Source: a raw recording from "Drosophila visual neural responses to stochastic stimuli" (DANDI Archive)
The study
The authors image neurons of the motion-detection circuit in the optic lobe of living fruit flies viewing visual stimuli. They alter single cell types to ask how the timing of excitatory and inhibitory inputs sets the speed tuning of direction-selective T4 (light edges) and T5 (dark edges) cells.

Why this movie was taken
It is one recording of many across genotypes, not chosen for what it shows, and may be uneventful. This female carries tetanus toxin in Mi4, an inhibitory input to T4, to block its synapses (label T4T5_GC6f_Mi4_TNT). T4 and T5 express GCaMP6f, brighter as calcium rises; two-photon, 930 nm. Left: fluorescence, fixed contrast. Right: dF/F against each pixel's 25th percentile in this clip, -57.3% (black) to +853.9% (white). The clip covers 0 to 59.69 s, the first 780 of 12762 raw frames, 4 averaged per frame (about 0.31 s), assuming 13 Hz. Frames appear already motion-corrected, so black margins and jumps can occur; 9 strongly shifted raw frames were moved back. Stripes or uniform flicker are probably stray stimulus light. Stimulus content and timing are not stored; scale is unknown; orientation may be rotated or mirrored.

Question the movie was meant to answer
How does T4 and T5 calcium activity behave over time during a visual-stimulus session when Mi4 output is blocked?

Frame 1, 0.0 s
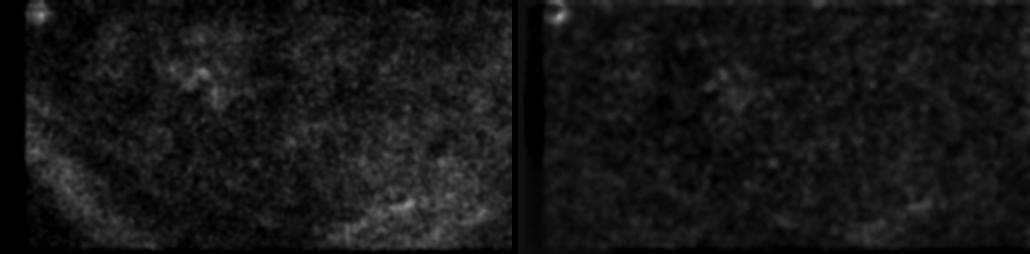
T4 and T5 cells are the first strongly direction-selective neurons in the fly's motion pathway. From other work, T4 dendrites in the medulla combine fast cholinergic excitation from Mi1 and Tm3 with inhibition offset in space, including slow GABAergic input from Mi4 on the trailing side. T5 cells do the equivalent for dark edges in the lobula, using Tm cells and CT1. Both send axons to the lobula plate, where four layers each carry one preferred direction.

Here tetanus toxin should cleave synaptobrevin in Mi4, stopping its vesicle release while other inhibitory inputs remain. If Mi4's delayed inhibition helps set when T4 excitation is cut off, T4 speed tuning should shift. T5 lacks this major direct input, so it offers a partial comparison, although GCaMP6f labels both and cannot separate them here.

At the start, most of the labelled population is near its resting calcium level: dF/F is low and grainy nearly everywhere. Resting GCaMP6f outlines broad bands of neuropil, probably T4/T5 processes, with dark tissue between them. A small branched patch of neurites and an isolated spot at the tissue's edge sit above baseline, the spot most clearly, suggesting local calcium elevation, though residual motion could brighten an edge spot. No coordinated response is visible.

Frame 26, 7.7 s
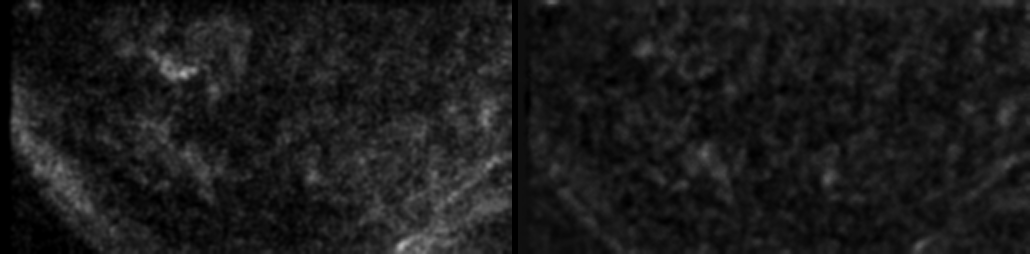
A few individual neurites, not the whole T4/T5 population, change their signal over these seconds. In the first 0.3 s the far neuropil border brightens briefly and fades by about 1 s, perhaps because the recording or display has just started. Below the branched patch, a short, elongated process rises above baseline by 2.5 s and stays up at 3.7 s. It weakens at 5.2 s, returns at 6.5 s along with a thin fibre leading toward the patch, and is fainter again by 7.7 s. GCaMP6f decays over several hundred milliseconds, so repeated calcium entry, driven by visual input or spontaneous, could produce this waxing and waning.

The tissue is also shifting, however, and the nearby patch sharpens and blurs, so part of the change is probably neurites moving through the focal plane. The edge spot seen at the start has largely left the field, which favours motion over calcium there, as does the line newly outlined along the far neuropil border. The broad bands otherwise stay near baseline, so there is no sign that losing Mi4 output leaves these cells tonically overactive, though without a control this is weak evidence.

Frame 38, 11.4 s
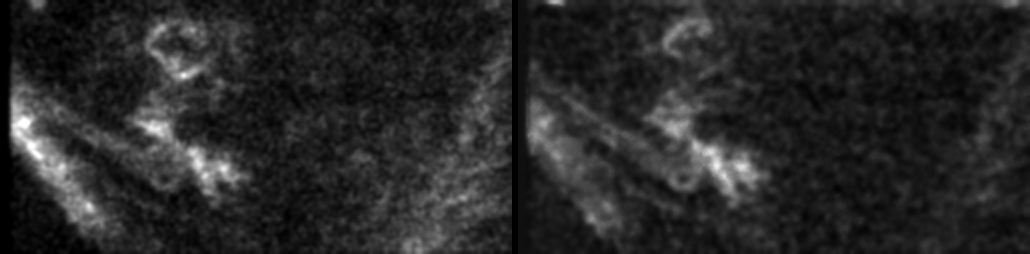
The labelled T4/T5 processes now show their first strong, regional response, and different groups rise in turn. Until about 10.2 s there is only a modest creep upward in the edge band, the near process and part of the far neuropil. At 10.8 s two narrow, roughly parallel strips of neurites and a spot beside the branched patch brighten. By 11.4 s the strips have dimmed, while the neighbouring branched arbor, the ring-like neurites above it and the broad band along the tissue edge are all well above baseline.

The background outside the tissue also brightens slightly from about 9 s, so the visual display is probably getting lighter. That stray light is far too weak and uniform to explain the response, and the far neuropil stays low. A light edge, the stimulus for T4 rather than T5, would fit, with rapid calcium entry through voltage-gated channels producing the rise. The handover would fit groups with different visual-field positions or preferred directions.

Newly resolved outlines, including the closed ring, suggest that some focal shift contributes. The edge band brightening in place favours real calcium there. Whether blocking Mi4 shaped this response cannot be told without controls.

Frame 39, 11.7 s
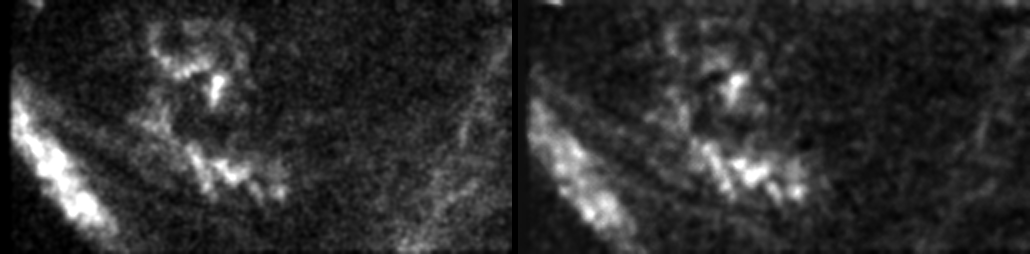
The response is still building and now reaches further along the T4/T5 processes. The broad band at the tissue edge has about doubled its dF/F since 11.4 s. The branched arbor, previously strongest near its base, now has several intense clusters extending away from the band, and a short process has brightened beside the ring. Only some processes rise, while the far neuropil stays near baseline, so excitation is probably local. Neighbouring retinotopic columns recruited by a moving edge would produce such a spread, but so could flickering or spontaneous input.

Part of the change in shape is probably movement. The ring has broken into an arc and the small loop beside the arbor has vanished. Neurites cannot remodel in 0.3 s, so a slightly different depth is probably in focus. Sideways displacement is small, however. The band doubles in place while the strips that rose first keep fading, so the handover between groups is not just a focal effect. No effect of silencing Mi4 can be inferred.

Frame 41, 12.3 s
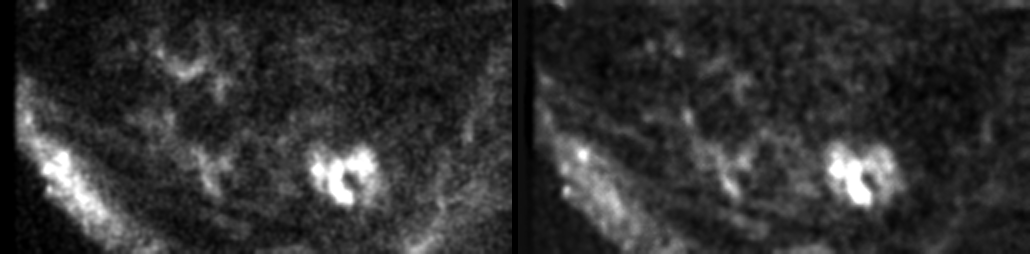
Activity now travels through the T4/T5 processes, with each group of neurites rising as the one behind it falls. At 11.7 s the branched arbor was strongest. By 12.0 s its most intense processes had lost about half their signal and a new set of branches beyond its far end had lit up. At 12.3 s an intense, compact, lobed cluster farther along dominates. The arc and far neuropil stay nearly in place, so sideways drift cannot explain this progression, though a focal shift may sharpen the cluster.

A moving edge exciting successive retinotopic columns would produce this sequence, but so could separate flickering inputs. The edge band dims only slightly, so it does not share the arbor's rapid turnover. The arbor's halving within about 0.3 s, if not partly focal, suggests calcium entry there ended promptly despite Mi4 block. T5 or the remaining inhibition could account for this, so it says little about Mi4's role.

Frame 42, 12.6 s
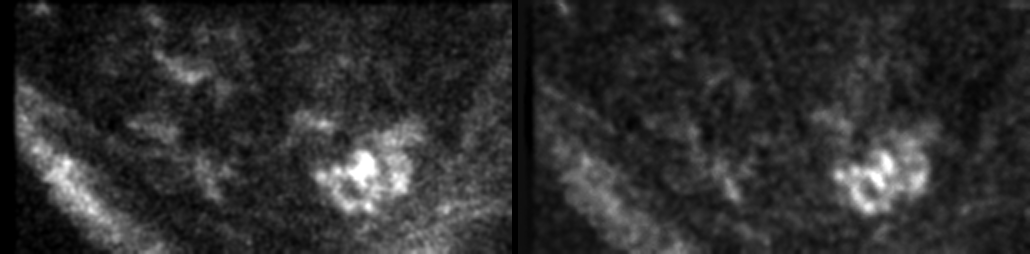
The calcium response stays partly in the far cluster of T4/T5 processes but spreads outward from it and becomes less intense. The thick branch that dominated at 12.3 s has given way to a beaded ring of smaller hotspots. Processes on the far side of the cluster, only weakly active at 12.3 s, have risen about fourfold, and a faint patch appears beside it. Much of the new activity overlaps the old, so excitation is being recruited in adjacent processes while calcium is cleared from those excited first. This is what a steadily moving edge would produce across neighbouring columns.

The ring and beads cannot have grown in 0.3 s. They could be varicose neurites around unlabelled profiles, revealed by a small change in depth; the far neuropil border also changes its outline, supporting some movement. The edge band dims further and the branched arbor stays modest, so neither shows prolonged activity despite Mi4 block, though nothing here separates T4 from T5.

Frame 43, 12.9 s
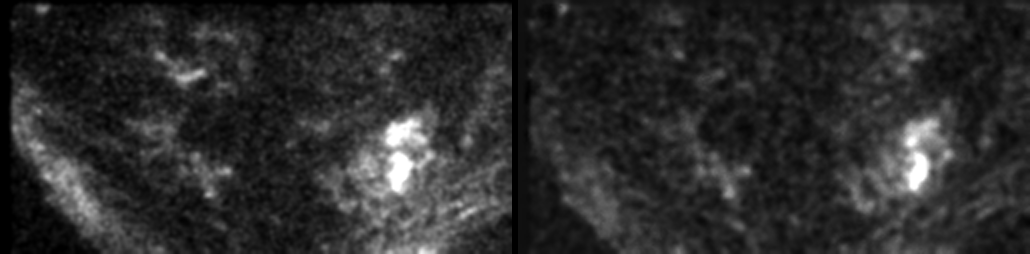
The calcium response moves on again, to the far side of the same cluster of T4/T5 processes. The beaded ring that led at 12.6 s has dropped to a faint outline. A process beside it, moderately active then, is now the most intense, and branches beyond it have risen too.

The ring's outline is still recognisable in nearly the same place, so its fall is probably real calcium clearance rather than loss of focus. A moving edge reaching successive retinotopic columns would explain the sequence, although separately timed inputs could too. The ring's rapid fall is close to GCaMP6f's own decay, so calcium entry there probably ended promptly.

The edge band keeps dimming towards baseline. The far neuropil shows more fibres in raw fluorescence but little dF/F, which suggests slight movement rather than recruitment. Mi4's contribution still cannot be isolated.

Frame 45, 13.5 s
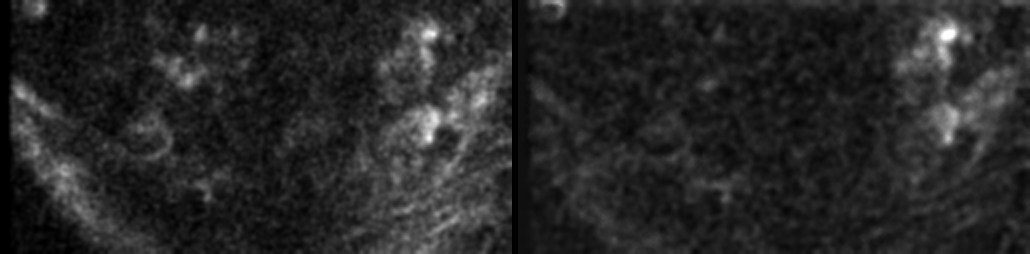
The calcium response is leaving the T4/T5 cluster and appearing in processes farther along and in part of the far neuropil. The process that dominated at 12.9 s is already much weaker at 13.2 s, while the branches on its far side form a rounded lobe. By 13.5 s that process has faded almost into the background and the lobe is dimming. A separate group beyond it, only faintly active before, now has the most intense spot. The adjacent stretch of far neuropil also rises in dF/F, so its earlier quiet was not lasting.

This extends the sequence and fits an edge reaching new retinotopic positions, with the two sites perhaps being different compartments or cell groups seeing the same part of space. However, the ring returns and the far fibres change outline, so a depth shift probably contributes. The edge band has fallen to about a quarter of its peak and is still declining, so none of the earlier sites shows a calcium plateau despite Mi4 block.

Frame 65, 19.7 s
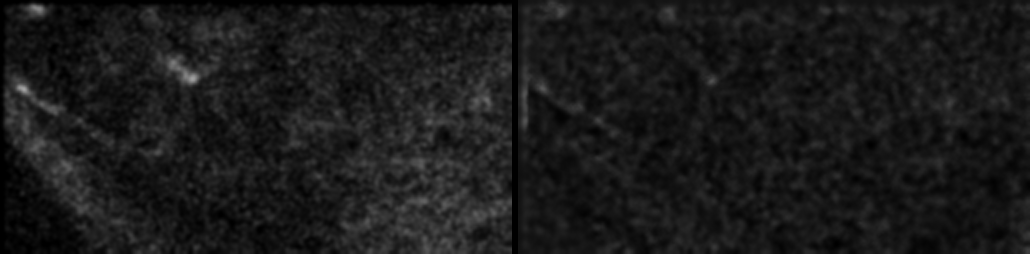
The T4/T5 response ends quickly, and the population is mostly quiet for the next several seconds. By 14.5 s both the intense spot and the neighbouring far neuropil have fallen nearly to baseline, and they stay low through 16.6 s. This fits calcium entry stopping and GCaMP6f decaying, so Mi4 block leaves no obvious lingering calcium here.

At 17.5 s the same far processes brighten again, to about half their earlier peak, but the edge band and near arbor do not join in and no orderly sequence follows. The background outside the tissue stays steadily lit, so no new edge crossing is evident; spontaneous or local input is more likely. The fibres beside these processes have disappeared, however, so a different depth is probably exposed. At 18.8 s thin processes stand out along the edge band and in the far neuropil, with darkened strips beside the first, which points to displacement more than calcium.

Almost everything is at baseline by 19.7 s. The far rise at 17.5 s is weaker and isolated, so it does not undo the reading of 13.5 s as the last step of a sweep.

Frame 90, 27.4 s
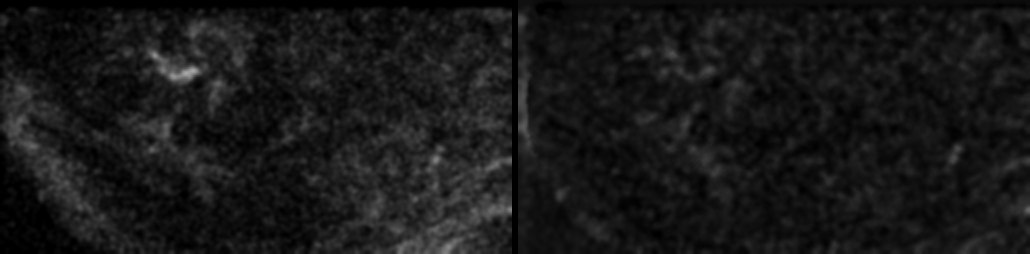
A second, shorter calcium response passes through the T4/T5 processes, again from the near arbor towards the far neuropil. After near-silence until about 22.8 s, a short process and nearby branches rise at 23.4-23.7 s. By 24.6-24.9 s they are dimming while a compact branched cluster farther along lights up, and the far neuropil rises slightly at 25.2-25.5 s. Peaks are about half those of the first response. The cluster is gone by 26.2 s although the near anatomy looks much the same, so its fall is probably calcium clearance.

The repeated order supports the advancing-edge reading, along much the same lane of neurites. This time the background outside the tissue darkens, so the edge is probably a dark one, the stimulus for T5. The edge band barely joins in. That would fit a band of T4 dendrites in the medulla, which should answer light edges but not dark ones, although the band is not identified here.

Many near branches stay faintly visible at 27.4 s with little dF/F, so a depth shift probably exposed some of them. Sites recover within roughly 1.5 s, with no obvious prolonged activity; if T5 dominates, Mi4 block should matter little directly.

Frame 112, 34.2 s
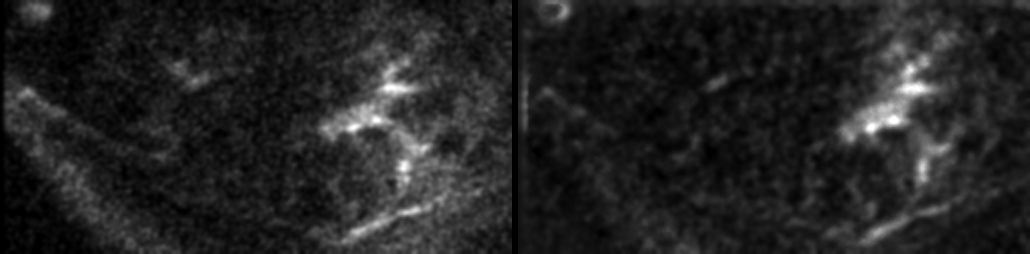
The T4/T5 processes rest at low calcium for more than five seconds, then a strong response enters from the far end and moves toward the near side. They stay near baseline through 32.9 s. At 33.2 s neurites at the extreme far corner light up first. By 33.5 s a neighbouring far group peaks, at 33.8 s a branched arbor nearer in rises with a narrow strip in the far neuropil, and at 34.2 s the arbor is strongest at a point nearer still. The corner is already dimming as the arbor peaks, and the active site moves much farther than the tissue does, so drift cannot explain the order. The ringed spot at the tissue's edge probably reflects displacement.

An edge moving the opposite way from the first two responses would recruit retinotopic columns in this order. The background outside the tissue also begins to brighten, so a light edge driving T4 is likely. Arbor and far strip advance together, as linked compartments or cell groups sharing a visual position would.

The edge band and near arbor stay quiet so far. The preceding rest again argues against tonic overactivity under Mi4 block.

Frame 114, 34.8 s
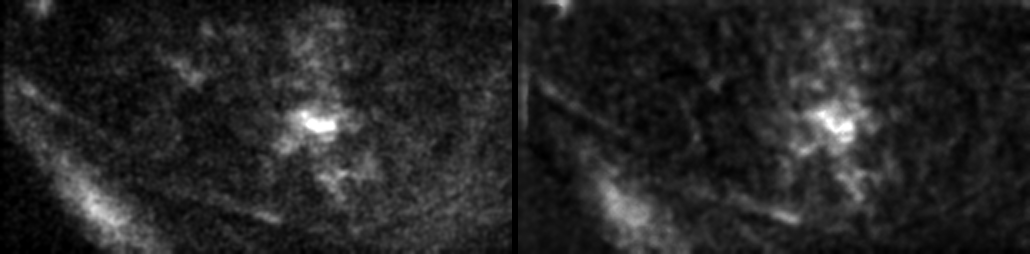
The T4/T5 response continues from the far processes toward the near side, opposite to the first two responses. At 34.5 s the far branches have dropped sharply and calcium peaks at the arbor's near end; by 34.8 s the peak has moved slightly nearer, with new branches lit beside it. The strip in the bordering neuropil shifts the same way, its original stretch fading as a nearer one brightens, and the edge band rises last. The near patch hardly moves, so sideways drift cannot explain this.

A reversed stimulus crossing successive retinotopic columns would fit, with arbor and strip as compartments or cell groups that share a visual map. The active arbor also lies in a lane beside, rather than on, the cluster that led at 12.3-12.9 s. Separate lanes for opposite directions are what T4/T5 axons in different lobula plate layers would give, since each layer receives cells of one preferred direction (PMC5582866); a focal shift could add to the separation.

The far branches fade about as fast as GCaMP6f allows, perhaps faster, and the fibre beside the edge band sharpens then blurs, so a focal shift probably contributes. No lingering calcium marks the sites left behind, but Mi4's role remains unresolved.

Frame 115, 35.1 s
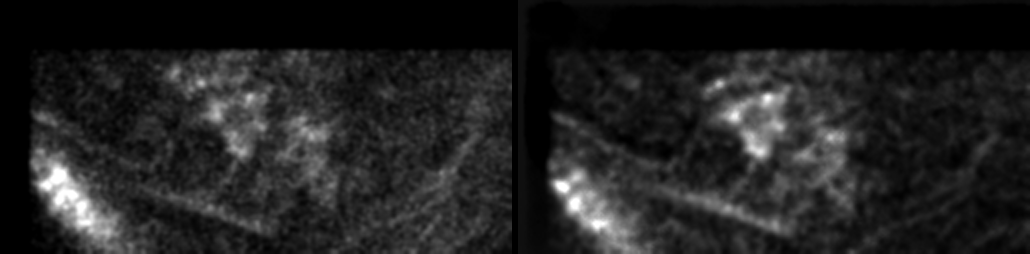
The T4/T5 response continues back toward the near side and has now reached the near arbor, while the edge band rises to its strongest level of this sweep. The process that peaked at 34.8 s is down to moderate calcium, and a group of beaded branches nearer the band, almost silent then, has taken over. The bordering neuropil strip also extends toward the band.

The tissue jumped in this interval and was realigned, and more far fibres are visible, so some of the new detail is probably a different depth. However, the band and strip stay roughly where they were while the peak moves much farther, so sideways displacement alone cannot produce the handover.

Near arbor and band are active together again, as at 11.4 s, but now late in a sweep rather than at its start. This supports a shared visual position and a reversed stimulus, though unseen timing leaves other inputs possible. The old peak's fall again shows no obvious lingering calcium under Mi4 block.

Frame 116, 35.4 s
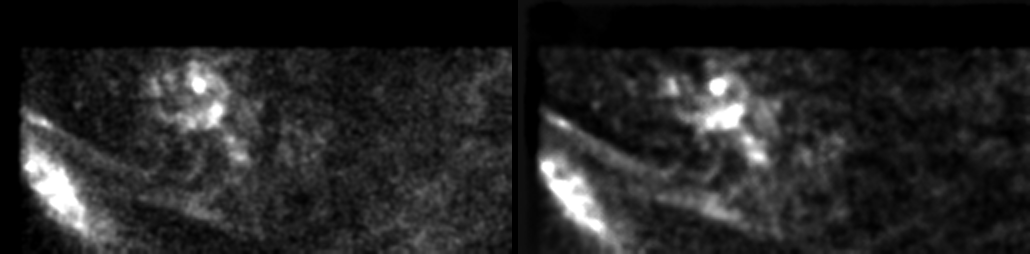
The T4/T5 response grows stronger as it moves slightly further toward the near side. The near arbor's ring of moderate hotspots gives way to a more intense compact spot and a lobed branch, trailing a beaded process on the far side; its mean dF/F more than doubles. The edge band rises only a little further, so it is close to its peak. Signal also rises at the near end of the fibre beside it. The process that peaked at 34.8 s is now almost at baseline, and the bordering strip fades on its far side. Successive retinotopic inputs from a moving edge would continue to fit, with new calcium entry outpacing clearance at the sites now reached.

The arbor's new shape cannot be growth in 0.3 s, and the far fibres visible at 35.1 s have vanished, so part of this change is probably a different depth. The scene is also still displaced, and the advance is small enough for displacement to contribute. The arbor's large rise while the band nearly levels off still favours real calcium there. Sites left behind fall promptly despite Mi4 block, but focal loss could hasten that fall.

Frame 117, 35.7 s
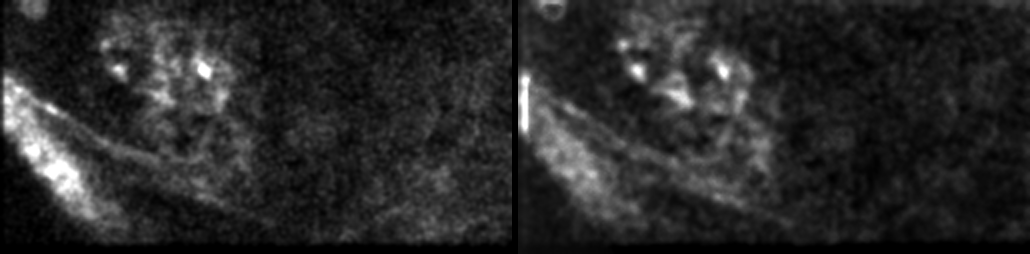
The T4/T5 response keeps spreading toward the near side of the arbor while the sites it peaked in at 35.4 s weaken. A pair of small hotspots now outlines a dark gap on the arbor's near side, where calcium was faint before, and the beaded process trailing on the far side has lost most of its signal. One compact spot still persists between them, so recruitment overlaps with decay. This continues to fit a moving edge reaching new retinotopic columns.

The edge band has just passed its peak. Its raw fluorescence falls by less than a tenth, so calcium there is still high. The much larger drop in dF/F comes mainly from the tissue jumping back into register with its baseline as the edge spot returns and the nearby fibre sharpens. The intense strip at the field margin reflects a poor baseline, not calcium. Mi4's role remains unresolved.

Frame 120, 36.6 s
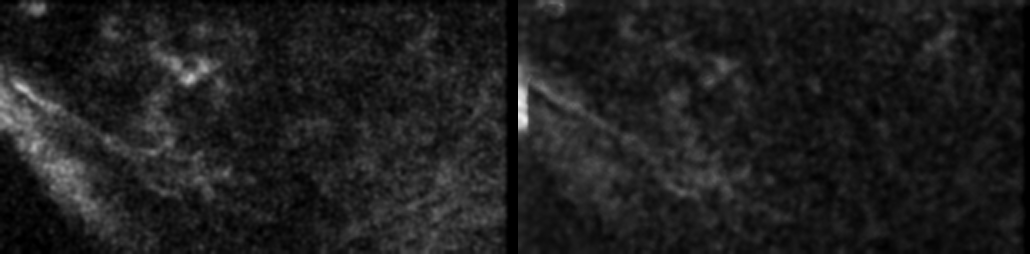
The T4/T5 response is ending. The sweep reaches its last near-side sites, then calcium falls toward baseline throughout the arbor and edge band. At 36.0 s the paired hotspots give way to a rounded patch just beyond them, which dims at 36.3 s and is nearly gone by 36.6 s. A thin process between arbor and edge band peaks latest, at 36.3 s, in the place where the first response began at 10.8 s. That mirror-image order is expected if an edge crosses the same visual map in reverse and leaves the part these columns cover. The scene hardly moves from 35.7 s onward, so displacement does not explain these steps.

The edge band dims progressively over about 0.9 s while staying recognisable. That pace fits calcium clearance plus GCaMP6f decay. Arbor branches and the near end of the fibre remain visible in raw fluorescence with little dF/F, probably showing resting indicator, and the returning far fibres suggest some depth change.

The band recovers without an obvious long tail despite Mi4 block, but T5 and the remaining inhibition could account for that.

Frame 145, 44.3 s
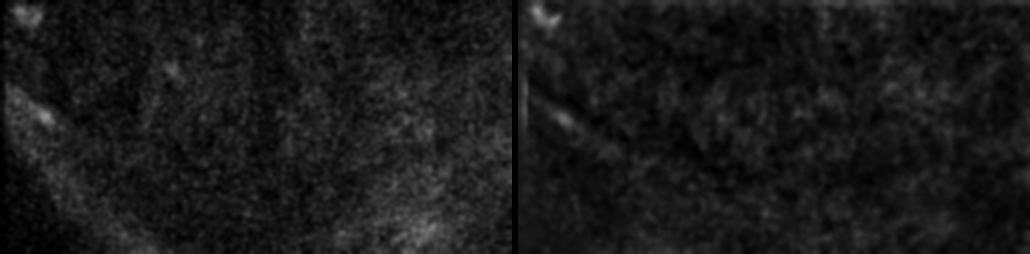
The T4/T5 population finishes recovering and then rests at mostly low calcium for about six seconds, with one brief local exception. The residual signal in the near arbor and edge band is almost gone by 37.8 s. At 40.9 s two far groups of processes flare weakly and fade within about 0.6 s, without any sequence across the tissue. The background outside the tissue stays steadily lit, so the display is probably bright and unchanging, and this flare is more likely spontaneous or local than a crossing edge. Recovery without an obvious rebound or new plateau again gives no sign of tonic overactivity under Mi4 block.

The fibre beside the edge band also changes, but its changes look like movement. It is a line at 37.8 s, a compact spot at 39.1 s, nearly absent at 40.6 s, a line again at 41.8 and 43.1 s, and a spot at 44.3 s. The near patch shrinks whenever the spot appears and is crisp when the fibre vanishes, so recurring depths probably explain both. This weakens my 35.4 s reading of calcium rising in that fibre.

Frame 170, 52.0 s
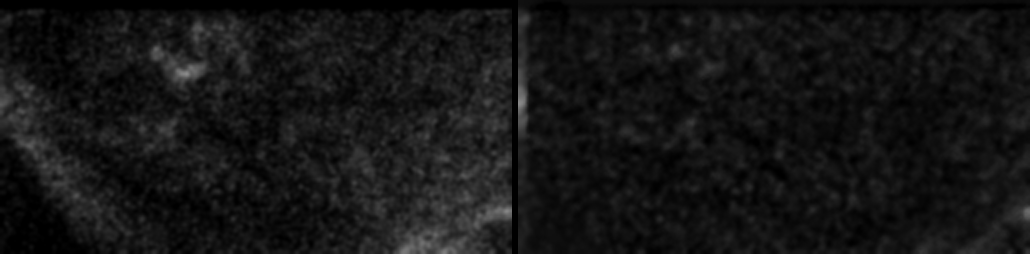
A fourth, weaker response crosses the T4/T5 processes from far to near, then the population goes quiet again. At 45.8 s a far group rises. By 46.8-47.1 s a pair of intense beads flares midway, with weaker activity fanning out beyond it. At 47.7 s branches of the near arbor lead, and at 48.0-48.3 s three beads in a row near the small near patch are intense while a thin process by the edge band rises faintly. Each step follows the last within about a second, as for the far-to-near response at 33-36 s, and again in the same lane of neurites.

The background outside the tissue darkens over these seconds, so a dark edge exciting T5 is the likely drive. The edge band stays silent, as it did during the earlier darkening, which fits a T4-only compartment. The beads look like varicosities along single neurites, so few cells respond strongly.

Both beaded sites stay faintly visible after their flare, so their fall within about 1.5 s probably reflects calcium clearance. The edge-band fibre lengthens, then disappears by 52.0 s as the near patch leaves the field and the far border emerges, so these changes are probably movement.

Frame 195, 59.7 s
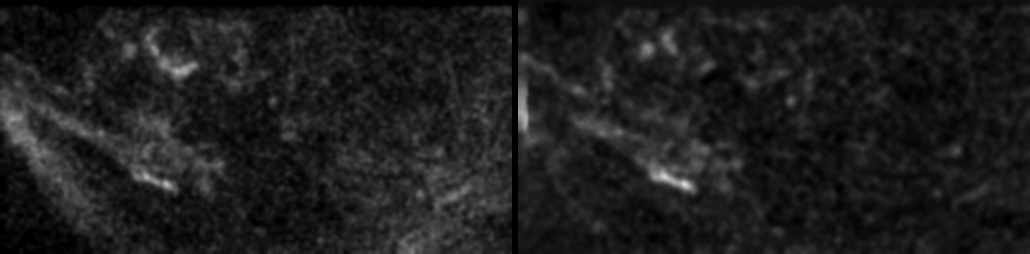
The T4/T5 population rests at low calcium for about five more seconds, then a near-side group becomes active as the clip ends. Until 57.2 s the neurites show resting indicator with almost no dF/F, and the background outside the tissue is at its dark level, so the display is probably dark. From 57.8 s a faint patch appears at the far margin and fades by 59.4 s. From 58.2 s one short process near the edge band starts to rise in the same place. By 59.7 s it is much more intense, joined by diffuse neurites around it, a fibre running beside the band and beads near the arc of neurites.

The background brightens again over these last seconds, and a faint far patch followed by this near process is also how the first response began at about 10-11 s. Another light edge entering from the near side is therefore likely, with T4 the likelier responder. The fibre and a fuller arc come into view together, however, so a depth change probably explains part of the wider rise. The band itself has risen only slightly.

The clip ends before any spread or recovery. The long quiet again argues against tonic overactivity, while Mi4's role in response timing remains unresolved.

